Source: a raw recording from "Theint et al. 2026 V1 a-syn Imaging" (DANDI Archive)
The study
The authors inject primary visual cortex (V1) of Thy1-jRGECO1a mice with alpha-synuclein pre-formed fibrils, which seed aggregates, or a control solution. They image the awake mice through a cranial window over the following months to ask how cortical alpha-synuclein pathology affects spontaneous and visually evoked activity.

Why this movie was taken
It is one of many sessions across mice, months and conditions (black screen or drifting gratings). This is mouse 698, head-fixed, 1 month after injection, facing a black screen with no grating stimulus. The file does not say which injection it received. The field is upper-layer V1. jRGECO1a, a red calcium indicator shown in grey, brightens when neurons and their processes fire; it does not report aggregates. Left: fluorescence. Right: same field, dF/F against each pixel's 30th percentile in this clip, black 0% to white +70%, smoothed, dim pixels damped; faint flickering grain is photon noise. Pixels 1.1 µm, each panel about 410 µm wide. Excerpt of 600 of 3000 raw frames (10 Hz), 4 averaged per frame: 150 frames, 0.4 s apart, 0 to 59.6 s. Rigidly aligned; motion in depth remains and bleaching is uncorrected. Orientation may be rotated or mirrored.

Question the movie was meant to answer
Which cells or processes show spontaneous calcium signals without a grating stimulus, when, how often, and are they isolated or shared across the field?

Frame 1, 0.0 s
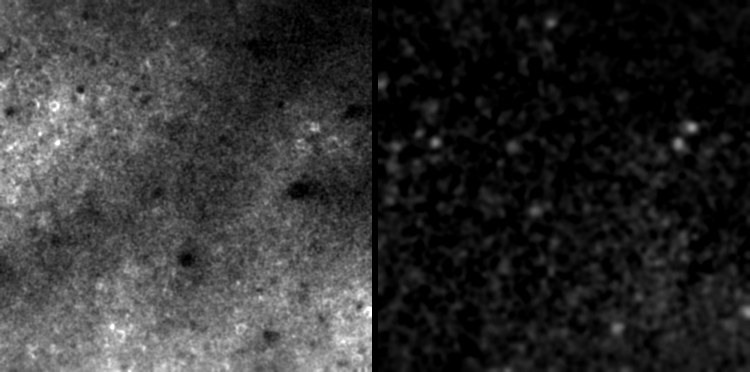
This is the upper-layer V1 network of an awake mouse: mostly excitatory pyramidal neurons embedded in a neuropil of dendrites and axons. When a neuron spikes, voltage-gated channels admit calcium, which binds jRGECO1a and brightens it. The signal falls quickly once spiking stops: in V1 of other Thy1-jRGECO1a mice, half is lost in about 0.11-0.18 s (PMC6181368). A flash in one 0.4 s view therefore summarises a spike or short burst, and a flash lasting several views implies continued firing. Some cell bodies appear as bright rings because the indicator is largely excluded from the nucleus, while the hazy glow between them comes from neuropil. The round dark gaps are probably blood vessels cut in cross-section, and the broad dim band is probably shadow from vessels above.

With a black screen, any firing should come mainly from recurrent cortical, thalamic and arousal- or movement-related input. The study asks whether seeded alpha-synuclein changes such activity, but this mouse's injection is undisclosed and aggregates are not labelled.

At this moment the network is largely quiet. A few soma-sized spots are raised above baseline: two neighbours within the ring-shaped cluster on one side, one in the dense group opposite, and others scattered far apart. Calcium is therefore elevated in sparse individual cells, with no field-wide rise. One frame cannot show whether these signals are rising or decaying.

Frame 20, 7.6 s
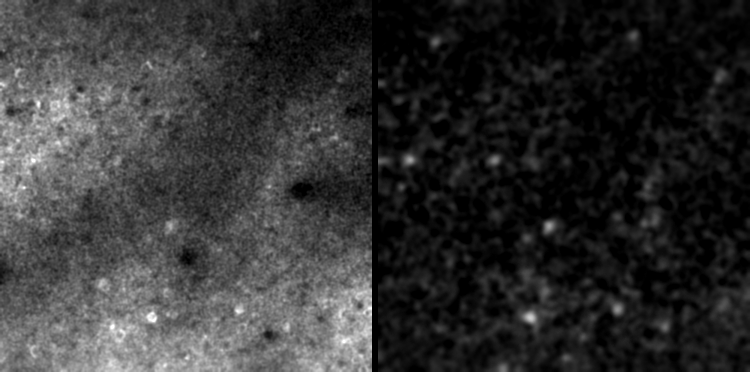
Activity passes through different sparse cells rather than sweeping the network. The neighbouring pair active at the start is back near baseline by 1.2 s, when one soma in the dense ring-rich group flares strongly; that cell is quiet again by 2.4 s. Other scattered neurons then take turns: a soma at the edge of the dense group at 2.8 s, one near the upper edge that nearly doubles its signal at 4.8 s, and a lower-field soma at 6.8-7.2 s. The somata lit at 7.6 s, including a clear ring in the lower field and a cell near a vessel gap, are mostly new. Such brief, cell-specific rises fit short spike bursts followed by fast calcium clearance.

A few cells recur. The edge soma of 2.8 s flares again at 6.8-7.2 s, its neighbour is raised around 2.4, 5.2 and 6.8 s, and one of the original pair brightens again at 6.0-6.4 s. A soma beside the largest vessel gap behaves differently: it stays raised from 4.4 to 5.6 s. Because the indicator clears faster than that, the cell probably kept firing.

The diffuse background also waxes and wanes by several percent across the whole field. Shared neuropil input could do this, but small shifts in depth or brightness could too, so I would not call it network synchrony.

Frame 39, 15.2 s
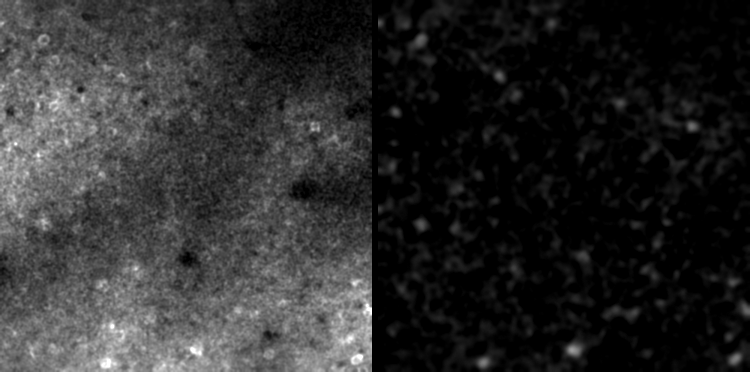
The network alternates between two short bouts of scattered firing and a near-silent spell. The cells lit at 7.6 s give way at 8.4 s to a strong lower-field flare with a dozen or more weaker somata, and by 8.8 s mostly a raised diffuse background remains. At 10.0 s one soma near the dense ring-rich group stands out above weak signals. A second wave of separate cells follows at 10.8 s, including a strong one at the field edge. At 11.2 s every cell and the neuropil between them sit at or below baseline: calcium has cleared from all of them within 0.4 s, which the fast indicator allows.

Activity returns with single dense-group somata, one at 12.0 s and a strong one at its upper margin at 12.4 s. By 14.0 s about eight or nine well-separated somata are bright together, including one beside the largest vessel gap, and at 14.4 s two different cells flare hardest while several of the first persist. Most fade by 15.2 s, when neurons near the lower edge take over.

The joint rise at 14.0-14.4 s could reflect a brief shared drive, such as arousal or movement, but one such moment could also be chance. The background is a poor guide: it rose at 8.8 s with few somata active. Its field-wide dip at 11.2 s may be reduced neuropil input, though a small depth or brightness change cannot be excluded.

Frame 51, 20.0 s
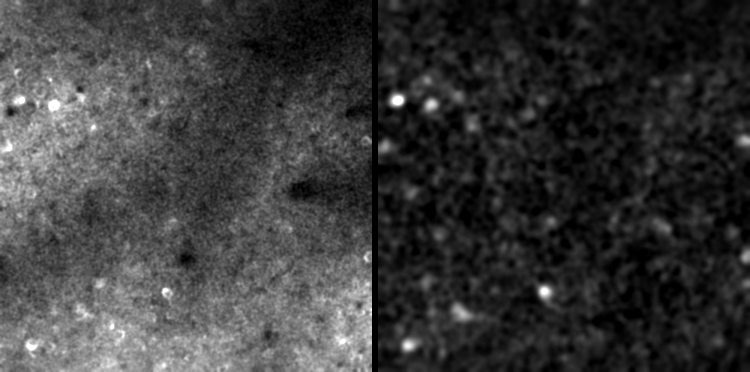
The network keeps handing activity between sparse neurons, now with some of the strongest single-cell flares so far. A lower-field soma fires almost alone at 16.0 s, and by 16.4 s scarcely any cell is raised; about six scattered cells rise moderately at 17.6 s. At 18.4 s one cell in the dense ring-rich group flares strongly, along with a corner cell already raised at 15.2 s. The dense-group cell dims only to about half by 19.2 s. That is slower than the indicator's own decay, so it probably went on firing at a falling rate. A neuron across the field then gives the strongest flash of this interval.

At 20.0 s several cells are raised together: two in the dense group, others in the lower field and at the edges. One lies immediately beside the 18.4 s cell, so these neighbours peak at different times, probably through separate spike bursts rather than shared neuropil signal.

Joint activation therefore recurs with mostly different members, which fits weak shared drive but also chance overlap. The diffuse background flips between neighbouring times and is low during the 18.4 s flare, so it does not track somatic firing.

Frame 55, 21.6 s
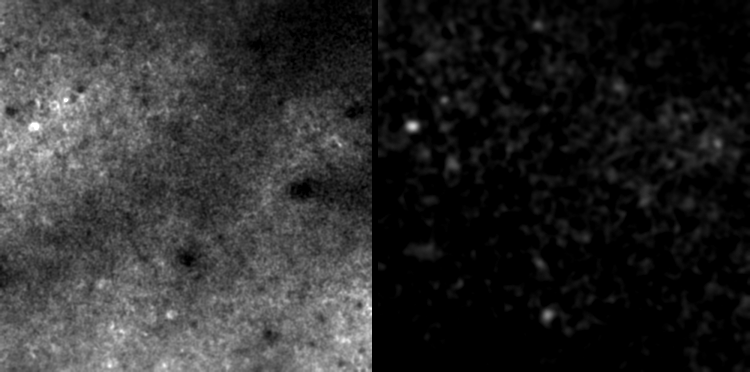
The network's shared spell of firing breaks up over about a second, and by 21.6 s one strong somatic flare stands out against a largely quiet field. The lower-field soma that was brightest at 20.0 s dims stepwise, from about 80% above baseline to a trace by 21.2 s. The indicator itself clears faster than this, so spiking probably tapered off rather than stopped. A second lower cell stays raised until 20.8 s, while a soma just above the smaller central gap peaks at 20.4 s, so activation is staggered rather than simultaneous.

At 20.8 s a ring-shaped soma across the field nearly doubles its signal and is almost back to baseline 0.4 s later. So fast a fall is what one short burst should give: in V1 of Thy1-jRGECO1a mice half the signal is lost in about 0.11-0.18 s (PMC6181368). The background also falls across the field at 21.2 s. Neuropil calcium could fall as fast, so the speed alone neither proves nor excludes a drop in shared neuropil input.

A neuron in the dense group, not one of the 20.0 s pair, then flares. A weaker lower soma is raised at both 21.2 and 21.6 s, making brief jitter a less likely explanation for it.

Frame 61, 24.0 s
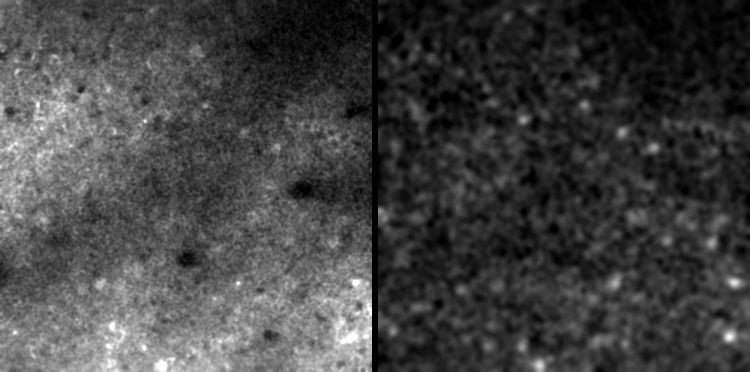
The network shifts from a few separate bursts to broader, weaker co-activation. The dense-group neuron that flared at 21.6 s stays bright at 22.0 s and is at baseline by 22.4 s, while a soma below the largest vessel gap flares at 22.0 s and has lost most of its signal 0.4 s later. Two cells are slower: one in the dense group stays raised from 22.0 to 23.2 s and one near the adjacent field edge from 22.4 to 23.2 s. Both outlast the background fall at 22.8 s, so they probably reflect longer or repeated spiking rather than focus jitter.

At 23.6 s a tight trio of lower-field neurons rises with several distant cells, including a ring below the largest vessel gap. Shared local input could recruit neighbours this way, but the trio fades by 24.0 s. Two other cells carry over, one brightening at the edge, as more somata join. The background rises about 9% above its mean, the highest so far, in every part of the field. The always-visible rings keep their brightness over the surrounding neuropil, and look blurred only because the neuropil between them is brighter. Shared neuropil drive is therefore a fair reading, though a small depth or brightness change cannot be ruled out.

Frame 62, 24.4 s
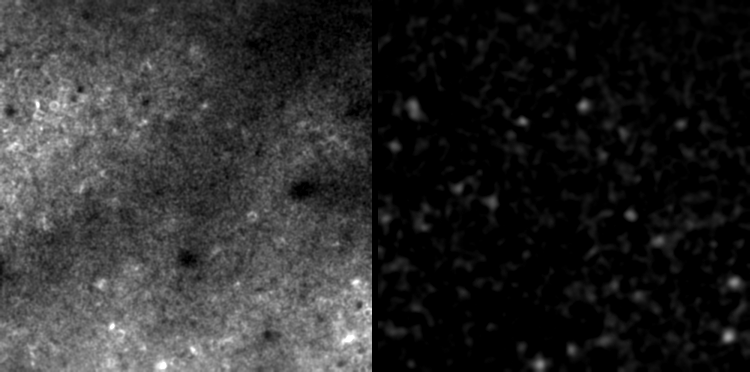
The broad rise of 24.0 s collapses within 0.4 s, leaving calcium raised in only a handful of separate neurons. The neuropil dims by about 11% across the whole field at once. The rings gain contrast, including one beside the largest vessel gap, but their brightness above the neuropil hardly changes, so it is the glow between them that has fallen. This fits a brief wave of shared neuropil activity ending: the indicator clears fast enough, and V1 neuropil is known to fluctuate coherently over the cortical surface (PMC5519560). An overall change in brightness or a slight shift in depth remains possible.

The cells that stay up through the fall are the more trustworthy: two near one edge of the field, one at the lower edge, and two in the upper middle, some dimmer. Persistence over 0.4 s probably means continued spiking. Other cells that were up at 24.0 s, including two upper ones, are near baseline.

The ring by the vessel gap has been raised since 23.6 s, through both the rise and the fall of the background, so its signal is real firing rather than refocusing. A spot in the dense group is newly raised.

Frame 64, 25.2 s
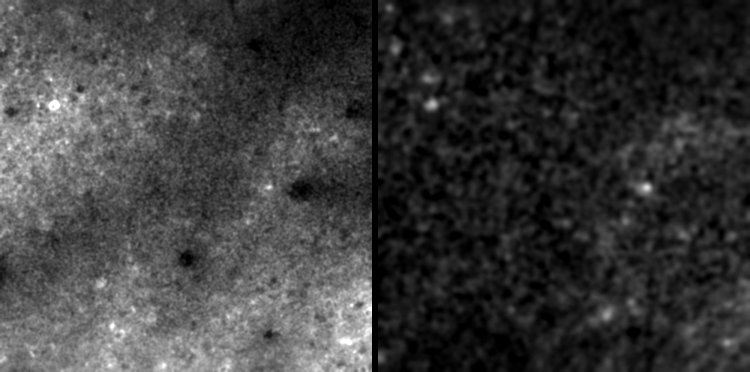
The network hands activity to new neurons while the background dips and recovers. By 24.8 s nearly every cell raised at 24.4 s is at baseline, and they stay low or very faint at 25.2 s although the background has recovered, so their calcium has probably cleared.

Three onsets are convincing. In the dense group, a neuron whose ring was already sharp at low signal at 24.4 and 24.8 s brightens strongly at 25.2 s. Because it was in focus beforehand, this is probably a spike burst. It lies beside, but is distinct from, the dense-group spot of 24.4 s. A soma next to the largest vessel gap rises faintly at 24.8 s, against a falling background, then strongly at 25.2 s; the neighbouring ring of 24.4 s has faded to a trace. A ring-shaped soma near the upper edge, the one that fired strongly at 4.8 s, rises by about half at 24.8 s and is still fading at 25.2 s as the background climbs. It has probably burst again.

The background dip at 24.8 s is deepest in one quarter of the field. A local lull in neuropil input or a slight tilt could produce that, and these frames do not decide between them.

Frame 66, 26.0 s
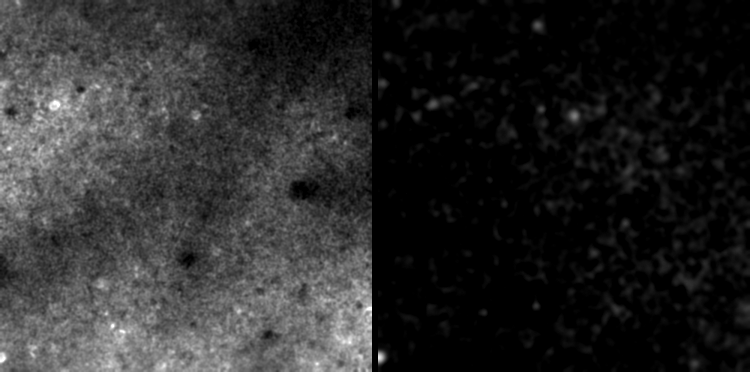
The dense-group neuron holds its burst: its calcium, about 35% above baseline at 25.2 s, is much the same at 25.6 s and still about 25% up at 26.0 s. It looks nearly dark at 26.0 s only because the background falls under it. The indicator would have cleared by then, so the cell probably kept spiking at a lower rate.

At 25.6 s the neuron beside the largest vessel gap stays active with a diffuse halo, perhaps nearby processes or out-of-focus signal, and is almost at baseline 0.4 s later. A lower soma brightens, a corner cell already rising at 25.2 s flares strongly, and a neuron below the dense group appears. This overlap is again sparse.

By 26.0 s most of these cells have cleared as the background drops across the field. Fast calcium clearance is enough to explain the cells; the background fall could be reduced neuropil input or a small depth or brightness change. The corner cell remains raised, and an upper-middle ring holds its modest elevation against the fall, making real calcium elevation likelier in both. A faint upper spot is new and less certain.

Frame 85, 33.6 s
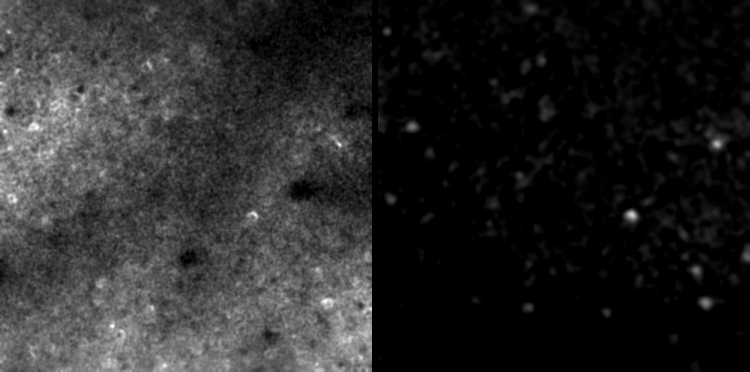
Sparse somata keep taking turns, with busy spells, a lull and some strong recurrent bursts. By 27.2 s the corner cell of 26.0 s is dark, and two neurons in the dense group flare strongly, with others near the vessel gap and lower in the field. By 28.4 s these have given way to mostly different cells, including a strong lower soma just beside one lit at 27.2 s. At 29.6 s almost no cell is strongly raised.

Firing then concentrates around the largest vessel gap. A ring-shaped neuron below it rises at 30.0 s, doubles its signal at 30.4 and 30.8 s, and decays through 31.2 s; a neighbour peaks with it at 30.4-30.8 s. Both outlast the indicator's decay, so they probably fired for about a second. A dense-group soma flares at 31.6-32.0 s, and bright somata near the lower edge and corner at 31.2 s are replaced at 32.4 s by another lower-edge neuron.

At 33.6 s the ring below the gap is bright again after some 1.6 s near baseline. It has almost certainly burst twice, because its first burst peaked while the background was at or above average and its second begins while the background is low; a returning focal plane would not do that. An elongated bright streak beyond the gap is probably a process or soma edge.

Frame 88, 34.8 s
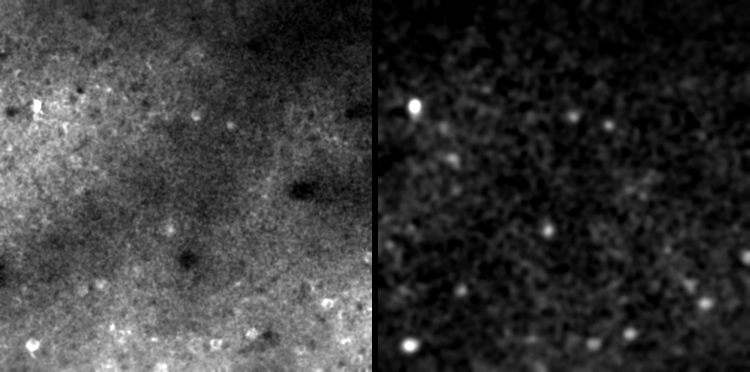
The network moves from one late burst into a shared rise across separate neurons. The ring-shaped neuron below the largest vessel gap doubles its signal at 34.0 s as the background recovers, completing its second burst. By 34.4 s it is down to about a fifth of that peak, a fall that this fast indicator can show once spiking stops.

A dense-group neuron begins to flare at 34.4 s and is stronger at 34.8 s, its slightly elongated shape perhaps including a proximal process or an abutting cell. An upper-middle soma and one near the smaller central gap also build over both times, fitting continued spiking. A lower-corner soma flares strongly only at 34.8 s, alongside weaker cells near the lower edge.

About ten scattered somata are now raised while the background rises only slightly, so a field-wide brightness shift is an unlikely explanation. Brief shared drive, perhaps from arousal or movement, is plausible, but staggered onsets and chance overlap remain possible.

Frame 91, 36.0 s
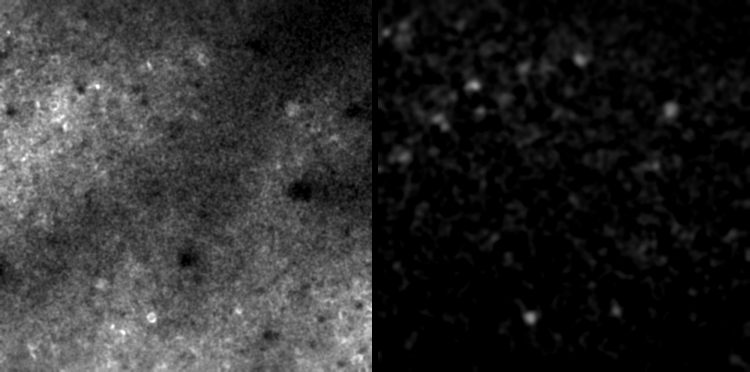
The shared rise of 34.8 s disperses cell by cell, and sparse activity passes to other neurons. By 35.2 s most of its members, including those along the lower edge, the upper-middle pair and the soma near the smaller central gap, are faint or clearly dimmer although the background has risen slightly. Calcium clearance after brief firing accounts for this. The dense-group flare shrinks at 35.2 s and is gone by 35.6 s. The lower-corner soma stays strong for another 0.4 s, then drops to a weak signal. A neuron below the dense group, weakly raised at 34.8 s, brightens at 35.2 s as the others fade, so the co-activation was loosely timed rather than tightly synchronous.

At the upper margin of the dense group, a soma rises at 35.2 s, peaks at 35.6 s against a falling background and is dimmer at 36.0 s, which makes a real burst likely. The same cell fired at 12.4, 14.0 and 27.2 s, so it is one of the more active neurons here.

The background fall is only slightly deeper in the lower field. New at 36.0 s are a soma above the largest vessel gap, an upper ring and a bright lower ring, probably fresh bursts.

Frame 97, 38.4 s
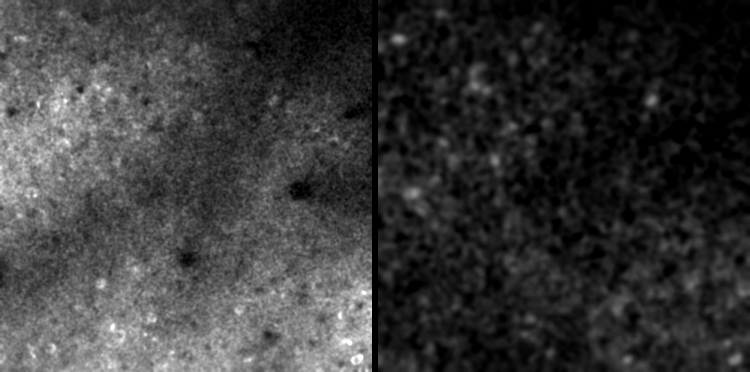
The network fires a brief, scattered group of bursts, falls quiet, and then re-engages a few of the same neurons. The lower ring of 36.0 s peaks at 36.4 s, about 70% above baseline, alongside a weaker lower soma, an upper-middle cell and several cells around the dense group, one of them strong, as the background also rises. By 36.8 s nearly all have dropped with the background. Half the indicator's signal goes in under 0.2 s in V1 of these mice (PMC6181368), so short bursts that simply end can explain the drop. One neuron at the edge of the dense group stays raised from 36.4 to 37.2 s, probably through continued spiking.

The lower ring is modestly raised at 37.2 s, bright at 37.6 and 38.0 s, and much dimmer at 38.4 s. It returned to near baseline at 36.8 s in between, so this is a second burst. A dense-group soma builds and fades over the same period; another at the opposite edge is already raised at 37.2 s, peaks at 37.6 s and is down to a weak signal by 38.0 s.

At 38.4 s a diffuse rise returns with only a few weak somata, again showing that background and somatic firing dissociate.

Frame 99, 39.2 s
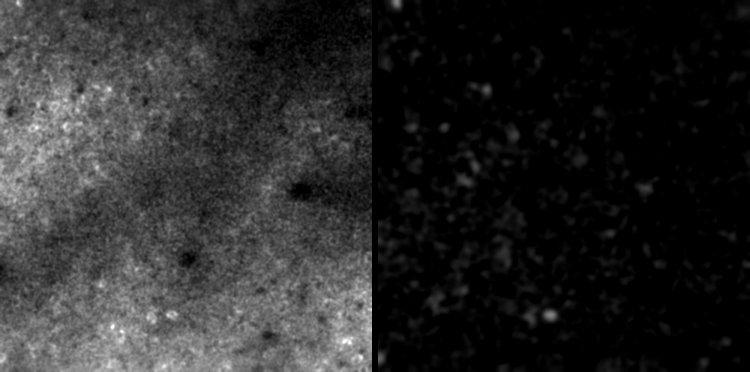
The network falls into another quiet spell, with only an edge cell and one lower-field neuron standing out at its end. The weak signals of 38.4 s do not develop into bursts: the upper soma across from the dense group is gone by 38.8 s, while a cell near the upper corner and one at the field edge below the dense group persist faintly, then fade by 39.2 s. Calcium is probably clearing after modest firing.

The diffuse background falls in two steps, reaching every quarter of the field and going slightly deeper on the vessel-gap side. It falls while hardly any soma is firing, so it follows something other than these cell bodies: input to the neuropil, or a small change in depth or overall brightness.

At 39.2 s the lower neuron brightens as a ring against this fall, to about 40% above baseline, after lying near baseline for the previous two views. It had fired weakly at 21.2-21.6 s, and a new burst is the likelier reading. A different soma, at the very upper edge, lights up at the same time. Faint spots in the dense group and beside the largest vessel gap are less certain.

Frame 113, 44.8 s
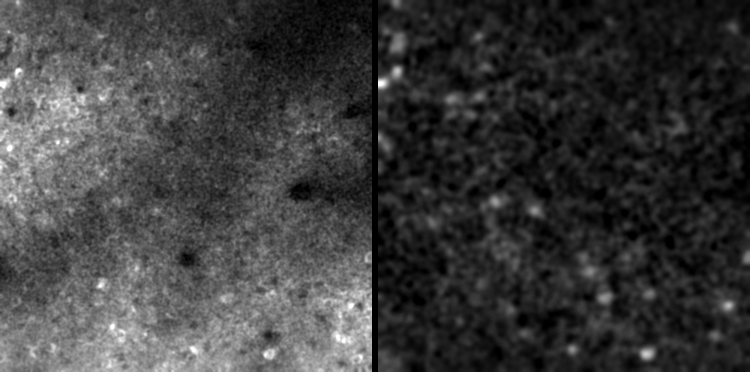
The network comes out of its quiet spell into repeated bouts of sparse firing. The upper-edge cell flares at 39.6 s, but at 40.0 s the lower neuron of 39.2 s is dark and almost nothing else is raised. Single strong bursts follow: a soma below the dense group at 40.4 s and two near the lower edge at 40.8 s. From 41.2 to 41.6 s the firing broadens to about nine clearly raised, widely separated somata, including one at the upper margin of the dense group, one across the field from it and one beyond the largest vessel gap. The last two are still raised, though much dimmer, at 42.0 s.

Activity then concentrates in the dense group. Of two neighbours about 20 µm apart, one leads at 41.6-42.0 s and the other flares at 42.8-43.2 s, suggesting separate spike trains. A third doubles its signal at 42.8-43.2 s and is still more than half raised at 44.0 s. A field-edge neuron, just rising at 42.8 s, then stays on a plateau of about 40% from 43.2 s to past 44.0 s before fading. These long signals outlast the indicator's decay and imply sustained firing.

At 44.8 s roughly ten scattered, mostly weak somata are raised, including a bright neighbouring pair near the dense group's outer edge. Weak shared drive or chance overlap could explain this.

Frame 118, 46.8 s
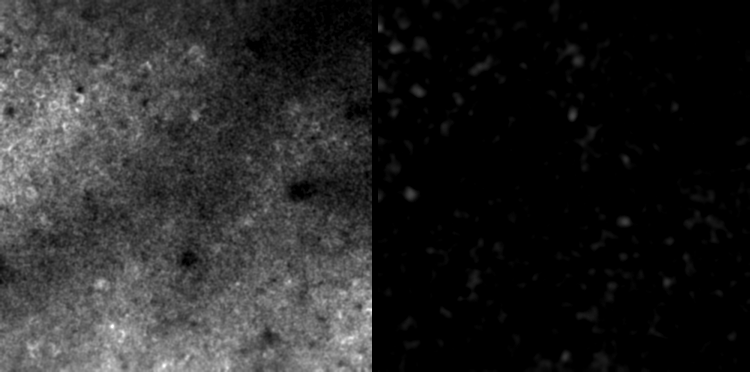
The network breaks its weak co-activation of 44.8 s into staggered bursts, mostly in and around the dense group, and then falls into an almost field-wide low. One of the neighbouring pair at the group's outer edge is gone by 45.2 s while the other fades more slowly, so the two cells probably spiked separately. A soma below the group builds at 45.2 s and peaks at 45.6 s as another flares in the group's upper part. By 46.0 s two different neurons there fire strongly, one of them the often-active cell at the upper margin. Local recurrent input could link these bursts, but their offsets argue against tight synchrony.

A lower-edge neuron is slower: already raised at 44.8 s, it peaks at 45.2 s and declines to a dim signal by 46.4 s. That is several times longer than the indicator needs to clear, so its firing probably tapered off.

The background falls progressively from 46.0 s, and by 46.8 s almost no cell is raised. The rings in the lower field keep their usual contrast with the neuropil, so the silence is not simply loss of focus; cells and neuropil seem to be quiet together. An upper-middle cell stays faintly raised through it, making its calcium elevation more credible.

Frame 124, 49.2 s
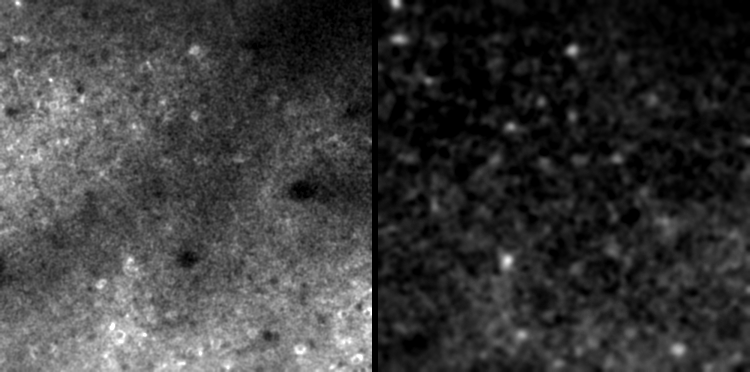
The network leaves its low and resumes sparse firing, first around the dense group and then in widely separated cells. Three different neurons flare at 47.2, 47.6 and 48.0 s, as expected for staggered, cell-specific bursts. The middle one is the soma below the group that fired at 45.6 s, now bursting again despite a background fall.

A soma beside the largest vessel gap stays bright at 48.0 and 48.4 s as the background falls, then drops to near baseline by 48.8 s as the background recovers. Its spiking is therefore credible, and calcium clearance is enough to end the signal. A corner cell jumps to about 80% above baseline at 48.4 s and is still about 60% up at 49.2 s across the same swings. A signal that long implies sustained firing.

Beside the smaller central gap, one neuron flares at 48.4 s and fades at 48.8 s, just as a neighbour begins to rise; that neighbour is strong at 49.2 s. These opposite changes argue for separate activity, though a local connection cannot be excluded.

By 49.2 s an upper-middle soma and lower-edge rings join. The lower-field background is raised too, so their weaker members are less certain.

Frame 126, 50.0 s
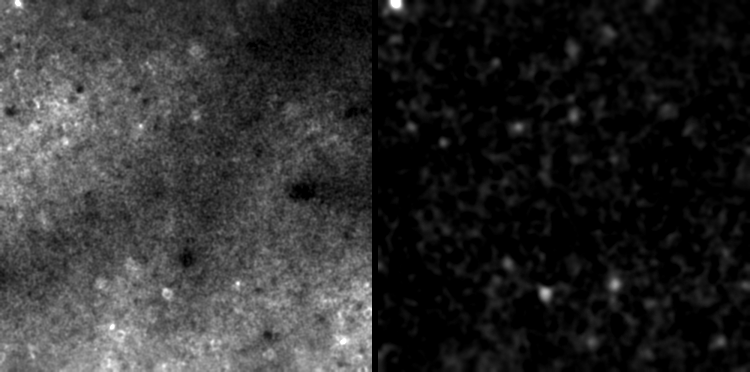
The network drops its 49.2 s group through one busy, weak instant and hands firing to new, scattered neurons. The soma beside the smaller central gap falls sharply by 49.6 s and is faint at 50.0 s, fitting calcium clearance after a burst. At 49.6 s unusually many somata are slightly raised. Among them a dense-group neuron flares and vanishes within 0.4 s, while a neuron across the field, barely raised at 49.2 s, peaks and then disappears. Several lower-field signals are also brief, including a ring near the lower vessel gap; one arc-like pair could be linked somata or a process. Such rapid losses are what the fast indicator gives when short bursts end.

By 50.0 s the background has fallen across the field, yet the corner cell, still about 50% above baseline at 49.6 s, climbs to about double and becomes the brightest signal. It has probably intensified its firing after nearly two seconds of prolonged activity. Two separated lower neurons also rise against the fall, probably fresh bursts. With these cells active, the background fall is not a silencing of the network.

